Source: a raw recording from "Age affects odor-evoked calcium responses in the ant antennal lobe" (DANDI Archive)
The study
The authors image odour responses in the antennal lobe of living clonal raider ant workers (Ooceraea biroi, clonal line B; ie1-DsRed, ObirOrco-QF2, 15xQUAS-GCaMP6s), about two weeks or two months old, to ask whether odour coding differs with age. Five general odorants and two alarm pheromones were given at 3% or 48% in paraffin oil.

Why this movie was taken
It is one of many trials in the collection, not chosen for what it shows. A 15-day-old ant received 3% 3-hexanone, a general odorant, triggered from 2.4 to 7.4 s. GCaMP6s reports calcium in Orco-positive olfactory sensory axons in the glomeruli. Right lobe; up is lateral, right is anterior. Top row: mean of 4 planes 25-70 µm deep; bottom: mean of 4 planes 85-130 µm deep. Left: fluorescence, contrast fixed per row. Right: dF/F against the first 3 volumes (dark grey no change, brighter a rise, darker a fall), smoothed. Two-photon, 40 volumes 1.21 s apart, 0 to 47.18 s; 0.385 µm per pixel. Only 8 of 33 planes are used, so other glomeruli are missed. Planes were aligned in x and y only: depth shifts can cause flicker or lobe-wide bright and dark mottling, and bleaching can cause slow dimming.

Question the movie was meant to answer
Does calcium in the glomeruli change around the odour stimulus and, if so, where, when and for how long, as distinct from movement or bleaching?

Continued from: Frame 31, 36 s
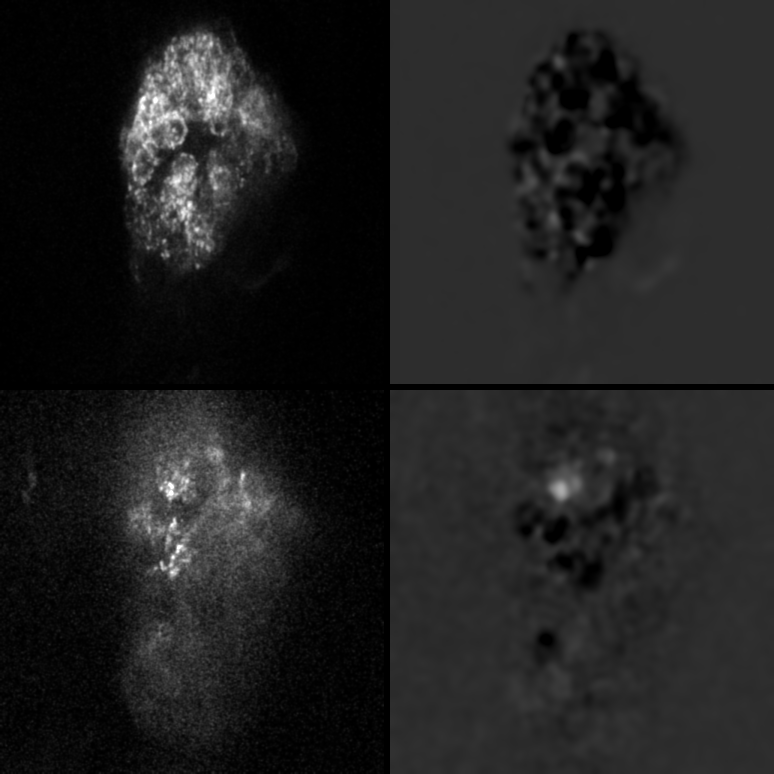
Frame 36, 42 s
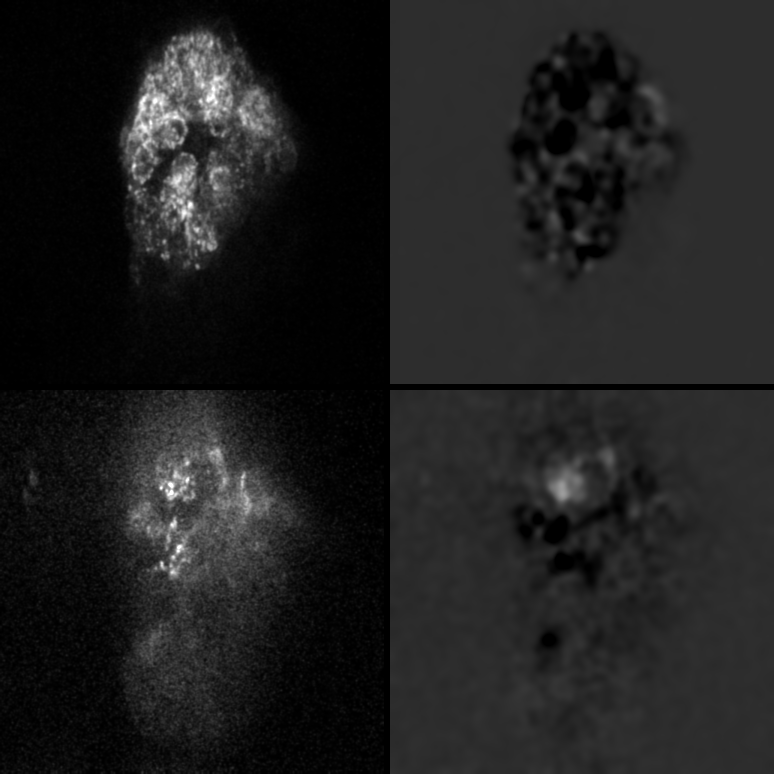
The deep axons show no new response 31-35 s after 3-hexanone ended; their earlier broad rise is over, and the lobe keeps flicking between depths. The deep anterior terminals and the large medial region rise together at 38 s and again at 40 s, when the anterior rise is stronger, each time falling back within one volume. Repeated one-volume losses across both regions fit displacement better than GCaMP6s decay. By 42 s a glomerulus at the shallow anterior rim is better defined and rises above baseline, while the deep anterior rise has gone.

The lateral patch stays raised through these swings, only dimming at 40 s, and is broader by 42 s. Calcium held up mostly since 19 s would need continuing activity, so a lasting depth offset is probably simpler, but spontaneous firing cannot be excluded. Either way, it began too late to be a direct odour response.

The dips beside the posterior clusters and the small medial dip persist, changing shape mainly at 40 s. Most shallow axons remain below baseline without a clear further decline.

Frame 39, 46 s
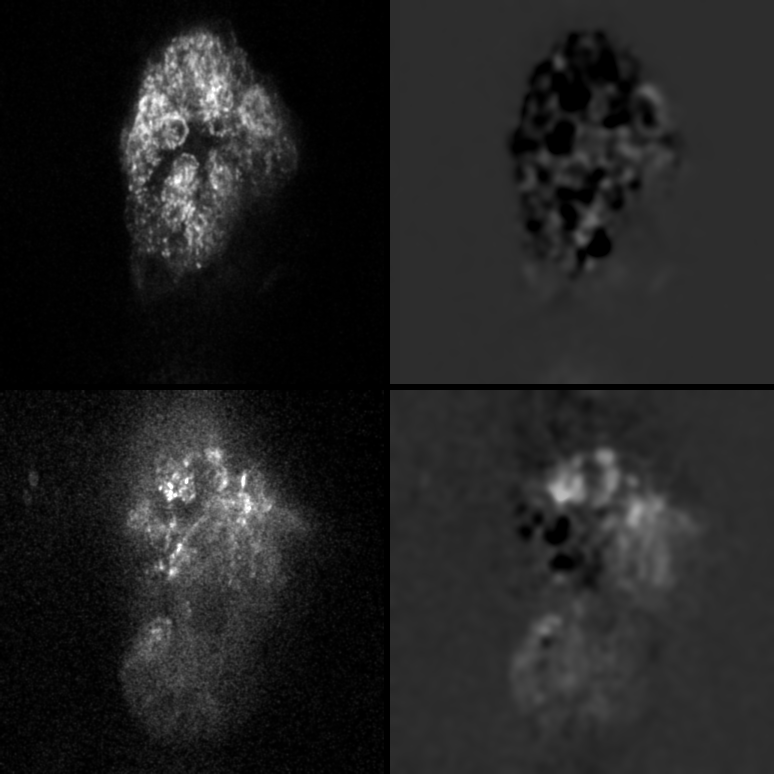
The deep axons brighten together at 46 s, nearly 39 s after 3-hexanone ended, probably because the lobe has swung back to a depth it visited earlier. Until 45 s, the deep anterior terminals and medial region stay near or below baseline. Then, within one volume, the axon strand becomes continuous, fine streaks and terminal clusters appear anteriorly, and dF/F rises along them. GCaMP6s can rise this quickly, so the redrawn anatomy, rather than the speed, argues against a burst of activity.

This excursion shows how much a depth shift alone can add: about 30% in both the anterior and medial regions. The small loop of terminals in the medial glomerulus also returns, much as at 6 s, and its dip shrinks within a raised rim. At 6 s, however, the medial region was raised by about 80% and that glomerulus far more than now, so displacement can account for part of the earlier rise but probably not all of it.

The lateral patch stays raised and a neighbouring glomerular outline joins it at 46 s, while the paired posterolateral dips persist. The shallow anterior rim falls below baseline at 44 s and partly recovers.

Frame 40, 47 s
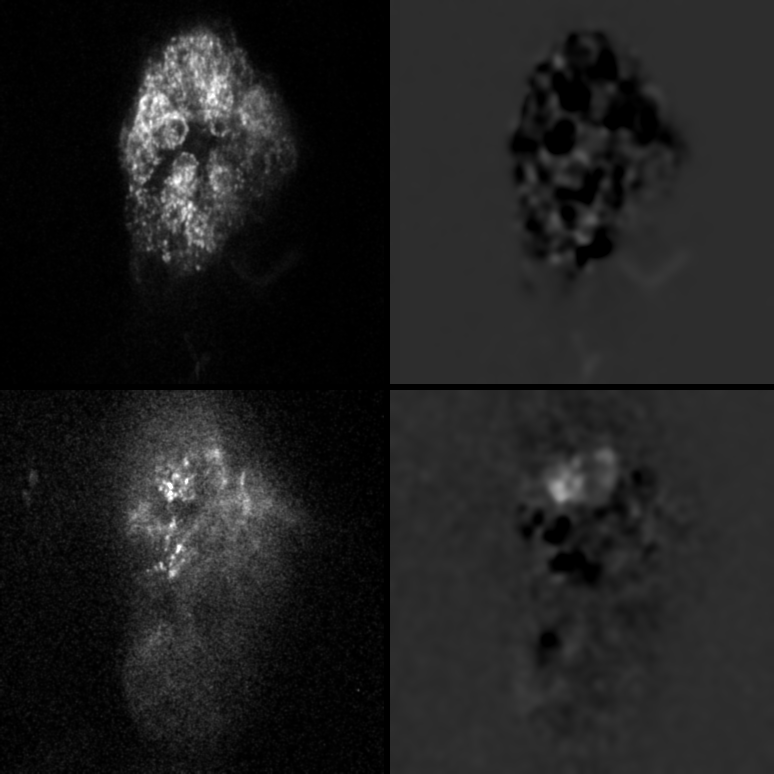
The deep axons lose the rise seen at 46 s within one volume, so it was probably another brief depth excursion rather than calcium entering and clearing. The axon strand breaks up, the anterior streaks and terminal clusters blur, and the medial loop of terminals disappears, leaving the small medial dip as a distinct spot. In the same volume the shallow anterior rim falls further below baseline, a small glomerular ring appears centrally, and the curved process returns beyond the anteromedial edge. Such loss of signal together with its anatomy is not how GCaMP6s decays.

The lateral patch and its neighbouring outline stay raised, though the outline weakens; lasting displacement or spontaneous activity remains possible. The paired posterolateral dips persist.

Over the whole trial, the deep anterior and medial axons probably did respond to 3-hexanone: a broad rise built up from 4-6 s, peaked at 6-10 s and faded over some 25 s, more slowly than the one-volume excursions. Its exact size and the glomeruli involved stay uncertain because motion was superimposed. No clear response is established in the shallow planes, and the lateral patch brightened too early and too unspecifically to count.

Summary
Olfactory sensory axons from the antenna end in glomeruli, and those that detect 3-hexanone should admit calcium and brighten GCaMP6s. At 0 s, terminals fill the shallow lobe and form discrete deep clusters. From 4-6 s, during odour delivery (2.4-7.4 s), the deep anterior and medial terminals brighten together. The medial region peaks about 80% above its pre-odour level at 6 s and the anterior terminals nearly 60% above at 10 s; both fade slowly and are near their starting level by about 34 s. The lobe also shifts in depth throughout. Brief excursions at 29, 35, 38, 40 and 46 s lift the same regions for one volume, by about 30% at most. Shallow axons sink unevenly below baseline by 36 s, probably from bleaching plus displacement.

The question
Calcium probably does rise around the odour, in terminals across the deep anterior and medial lobe, from about 4-6 s, peaking at 6-10 s and lasting some 25 s. Three things favour calcium over movement: the medial rise is far larger than any later depth excursion, it fades smoothly while anatomy flickers, and the same two regions brighten at 6-7 s in a second 3-hexanone trial from this ant but only weakly with isopropanol. A second ant given 3-hexanone shows a stronger rise in a similar deep crescent from 5 s; a third shows only smaller, more local rises. Movement still distorts the anterior time course, at 4, 10 and 13 s especially, and odour-evoked movement cannot be fully excluded, so single glomeruli and exact sizes cannot be given. The shallow anterior rise at 4-8 s drops in one volume and is probably displacement. The deep lateral patch, low at 0 s and bright near 2.4 s, is not a convincing response, since it was climbing before the odour and does the same with isopropanol. The paired dips from 5-8 s lie posterior to it and also occur with isopropanol. Weak or unsampled responses cannot be excluded.

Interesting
1. The deep rise outlasts the odour, the medial region losing half its peak only about 8 s after offset. Odour may linger at the antenna, the axons may keep firing, or GCaMP6s may clear slowly from strongly loaded terminals. I am fairly confident of the slow decay but not of its cause. Odour-concentration measurements, antennal recordings and depth-corrected imaging across all 33 planes would separate these, with paraffin-oil trials as controls.

2. Several shallow glomeruli appear as rings at 0 and 13 s, while others look filled. Sensory terminals may occupy different zones in different glomeruli. I am confident of the rings but unsure of the cause, since section depth alters them. High-resolution stacks with synaptic staining and labelled projection neurons would test this.

3. Thin processes appear beyond the lobe's medial and anteromedial edges, and one looks branched at 47 s. They could be stray Orco-positive axons or autofluorescent tracheae. Their identity is uncertain. Ants lacking GCaMP6s, anti-GFP staining and axon tracing would distinguish these.

